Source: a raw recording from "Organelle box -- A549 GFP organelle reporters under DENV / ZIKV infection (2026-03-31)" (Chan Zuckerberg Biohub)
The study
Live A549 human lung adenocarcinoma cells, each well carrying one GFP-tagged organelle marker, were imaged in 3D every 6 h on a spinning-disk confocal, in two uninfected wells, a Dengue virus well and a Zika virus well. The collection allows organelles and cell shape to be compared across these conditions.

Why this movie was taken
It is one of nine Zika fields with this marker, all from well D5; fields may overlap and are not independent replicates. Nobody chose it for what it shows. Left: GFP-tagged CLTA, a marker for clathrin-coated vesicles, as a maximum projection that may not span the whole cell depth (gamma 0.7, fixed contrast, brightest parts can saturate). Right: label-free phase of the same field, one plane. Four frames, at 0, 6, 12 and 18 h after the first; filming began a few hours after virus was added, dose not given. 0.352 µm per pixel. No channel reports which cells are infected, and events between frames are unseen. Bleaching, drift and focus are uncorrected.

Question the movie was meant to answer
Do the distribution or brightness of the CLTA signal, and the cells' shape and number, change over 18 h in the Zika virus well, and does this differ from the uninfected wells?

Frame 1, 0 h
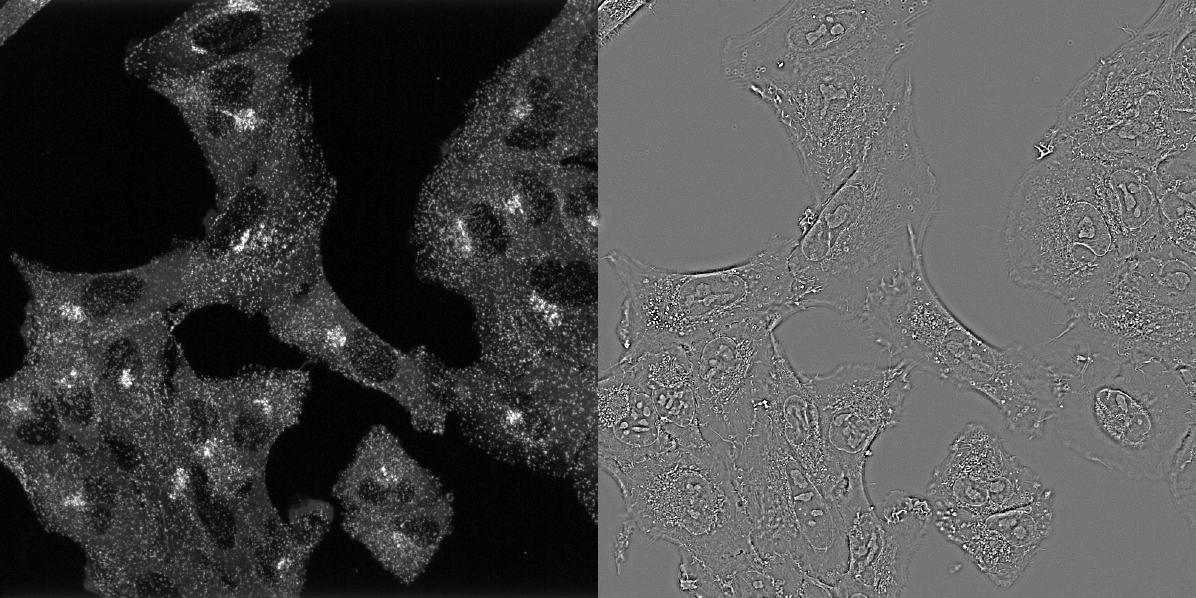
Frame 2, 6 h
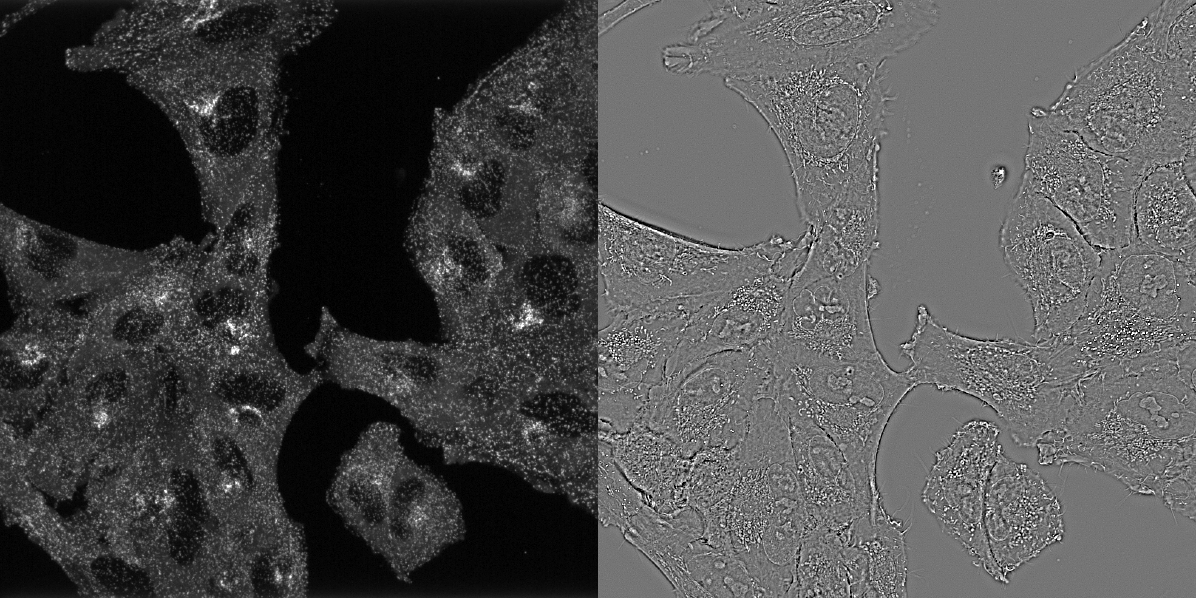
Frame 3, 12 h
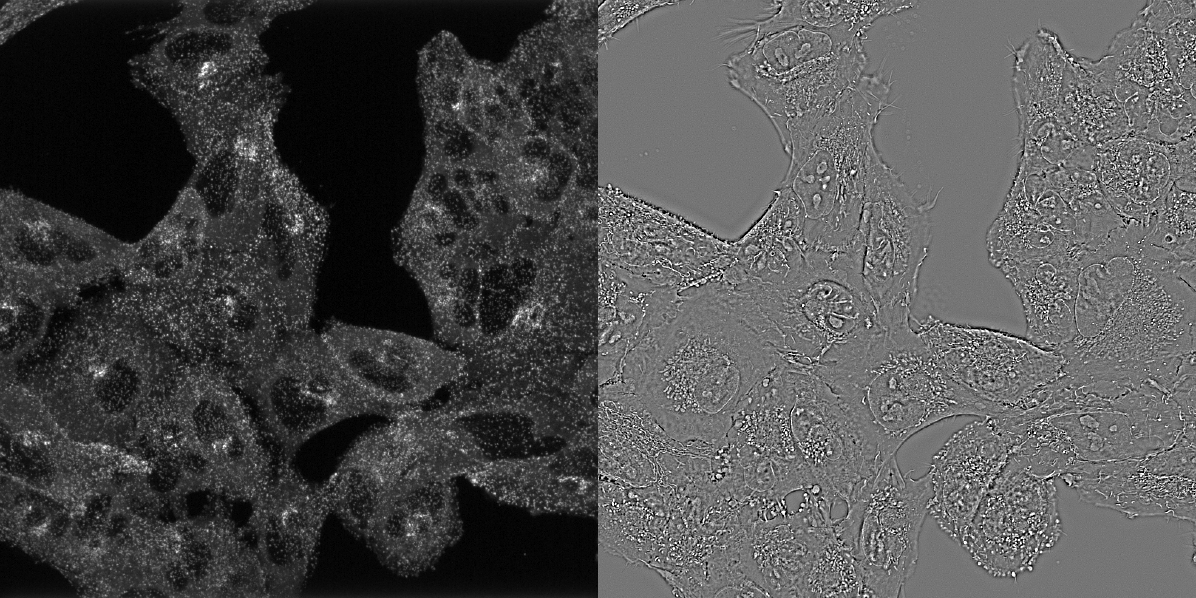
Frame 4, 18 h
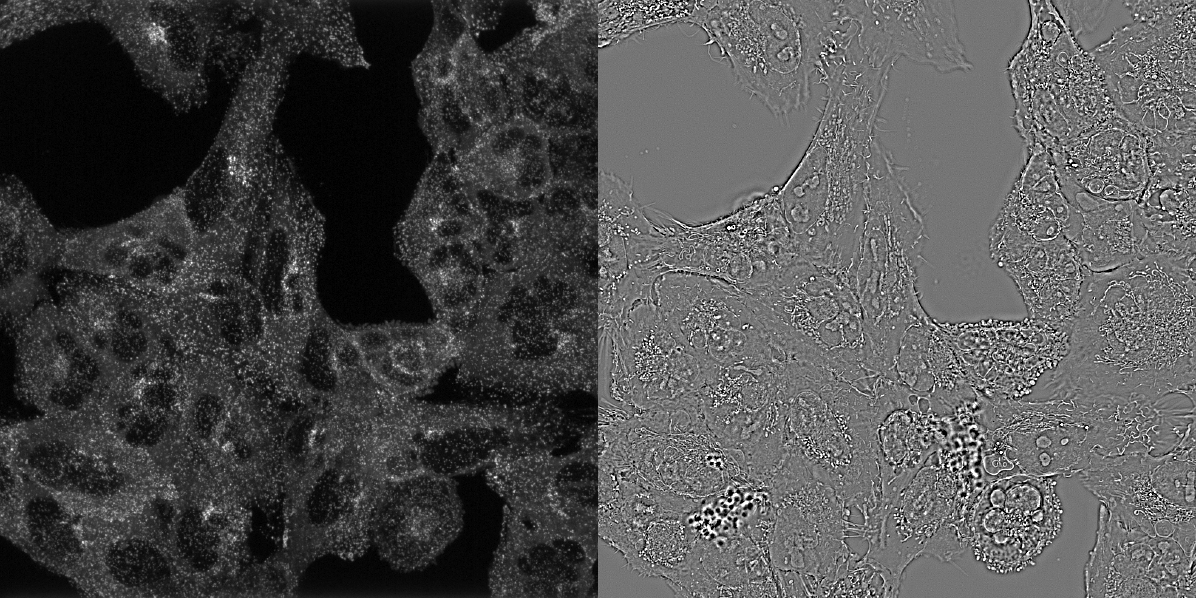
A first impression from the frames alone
CLTA-poor areas become multi-lobed and are grouped around a residual clathrin patch in many cells. Seen: at 0 h most CLTA-poor areas are smooth single ovals. At 18 h several left-island cells show two to four dark lobes, or a kidney shape, grouped around a looser central CLTA patch, and similar multiple areas appear in the right island at 12 h. Inference: a shared geometry in several cells suggests something at the cell centre is indenting or splitting the nucleus, or that large clathrin-free compartments form around the Golgi/centrosome region. In other work Zika builds a compartment beside a bean-shaped nucleus (PMC8699624). Faulty mitosis giving lobed or multiple nuclei is a distinct alternative. Lobed areas also occur in uninfected fields, so a higher frequency here still has to be shown.

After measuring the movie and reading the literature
Lobed nuclei around a loosened clathrin patch
In two Zika fields, 11 of 31 scored cells had multi-lobed clathrin-poor areas at 18 h (0 of 21 at the start), against 5 of 47 in three uninfected fields; some are folded nuclei, but one uninfected well had similar cells, so a virus effect is not shown.

The tests that would decide this could not be run: there is no DNA, lamin or infection marker, and the GFP is a projection without slices. What follows is shape scoring in one Zika well.

The first reader saw clathrin-poor areas become multi-lobed around a residual clathrin patch. The shapes are there at 12 and 18 h in both islands. They are not unique: kidney and multi-lobed areas occur at 0 h elsewhere, including an uninfected field.

What are the lobes? In phase, 10 of 18 multi-lobed cells at 18 h show a deeply lobed nuclear outline, often with nucleoli in the lobes and a granule-rich hub beside it. But only 2 of 7 in the main movie were confirmed this way; the others were unreadable or not deeply lobed. So nuclei are the best account overall, while small vacuoles, gaps and stacked neighbours stay open in this movie.

Is it commoner with Zika? Multi-lobed cells went from 0/21 to 11/31 in two Zika fields and from 2/31 to 5/47 in three uninfected fields. The cell-level p is 0.011, but 0.15 against uninfected well B5 alone; un2_4 (3/14) is close to ZIKV_7 (4/15), and dengue did not clearly rise (1/10 to 2/17). Phase scoring gave 6/17 against 4/45, with nearly half the Zika nuclei unreadable, and no difference once notched nuclei were added. Kidney shapes were not enriched, and an automated shape measure found nothing, though it is weak. A Zika excess is about as likely as not.

The bright centre differs more clearly: 3.0-3.3 times the crop median at 18 h in three infected fields, 4.1-4.8 in three controls, from 4.6-5.5 in all at 0 h. Saturation is higher in controls and would shrink this gap. Cell thickening in the projection or focus could contribute, and lobed cells do not have weaker patches than their neighbours, so the two changes are not linked.

Projection alone is unlikely to make a dark lobe where signal exists, but a projection that misses part of the depth, or overlapping cells, could split or merge dark areas. Single-plane phase argues against this only where an outline can be read.

The nearest opened paper, PMC8699624, reports a bean-like nucleus beside the Zika compartment; PMC8648732 reports dispersal of a Golgi marker with both viruses. What is left is possible multi-lobed folding, with petal-like nuclei in 3 of 13 infected and 0 of 5 uninfected multi-lobed cells, chosen by eye. Cause is untested; ordinary A549 lobulation and faulty mitosis remain live rivals.

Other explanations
1. Ordinary A549 lobulation plus field or well variation. For: lobed nuclei in un2_4 at both times (2/11, 3/14) and 2/15 in un2_7; only one Zika well; p=0.15 against B5. Against: 0/21 to 11/31 in two Zika fields. About 50% as the whole account of the excess.
2. Faulty mitosis leaving lobed or several nuclei. For: apparently separate bodies (crop 26; right island at 12 h). Against: some outlines are continuous. Division cannot be followed at 6 h spacing; no DNA stain. About 20% as contributor.
3. Clathrin-free compartments or vacuoles. For: in the main movie 5 of 7 multi-lobed cells were not confirmed as deeply lobed nuclei in phase (crops 2, 28, 47, 69, 74). Against: readable cases, mostly elsewhere, have nuclear outline and nucleoli. About 15% for most lobes; not excluded for the main movie.
4. Projection of stacked neighbours, or gaps between cells. For: crops 26 and 108 seem to hold two nuclei, 69 may be a gap; cells are more crowded at 18 h. Against: one-plane phase shows clefts within one outline in several cells. Z-slices not available.
5. Cell thickening, focus or bleaching for the weaker patch. A raised cytoplasmic median in the projection would lower peak/median; field median GFP did not rise (0.095 to 0.087 in the main movie). Not excluded.

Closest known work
Nearest, PMC8699624 (passages opened): Zika viroplasm, toroidal in 60% of infected cells at 24 h, with the nucleus typically distorted into a concave 'bean-like' shape, centrosome and Golgi microtubule centre close by. Same: nucleus deformed around a perinuclear centre. Different: cell line named in the passages read is SNB19, one concavity rather than several lobes, no clathrin, no lobe counts. Left as new: only possible multi-lobed or petal-like nuclei in A549, and clathrin light chain as marker.
PMC8648732 (passages opened): dengue and Zika disperse GM130 at 48 h in Vero, BHK-21, C6/36; close to the looser patch, but cis-Golgi and no nuclear shape in the passages read.
PMC10754076 (passages opened): Zika ER clusters converge into perinuclear compartments; nuclear lobing not in the passages read.
PMC10766649 (passages opened): SUN2 links cytoskeleton and nucleus in flavivirus replication; my words found no nuclear-shape result.
PMC13517270 (abstract and word search): NS3 builds a compartment beside the nucleus; no nuclear-shape hit in the text.
Abstracts only: PMC5180086, Zika mitosis abnormalities in neural progenitors; PMC11647624, vimentin at concavities of lobulated cancer nuclei, no virus; PMC4350100, lobulation from microtubules at telophase, no virus.

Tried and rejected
Automated dark-area solidity and small/large ratio: solidity did not separate wells; outlines include gaps and fragments. Kidney shape as the marker: not different. Notched plus lobed in phase: not different. Link between lobing and patch strength within wells: none. Vacuoles: unlikely where phase is readable, not excluded in the main movie. Not possible here: z-slices, DNA, infection marker, second scorer. Folders of some unopened movies were listed by the sandbox but not used; only the main and five opened movies were analysed.

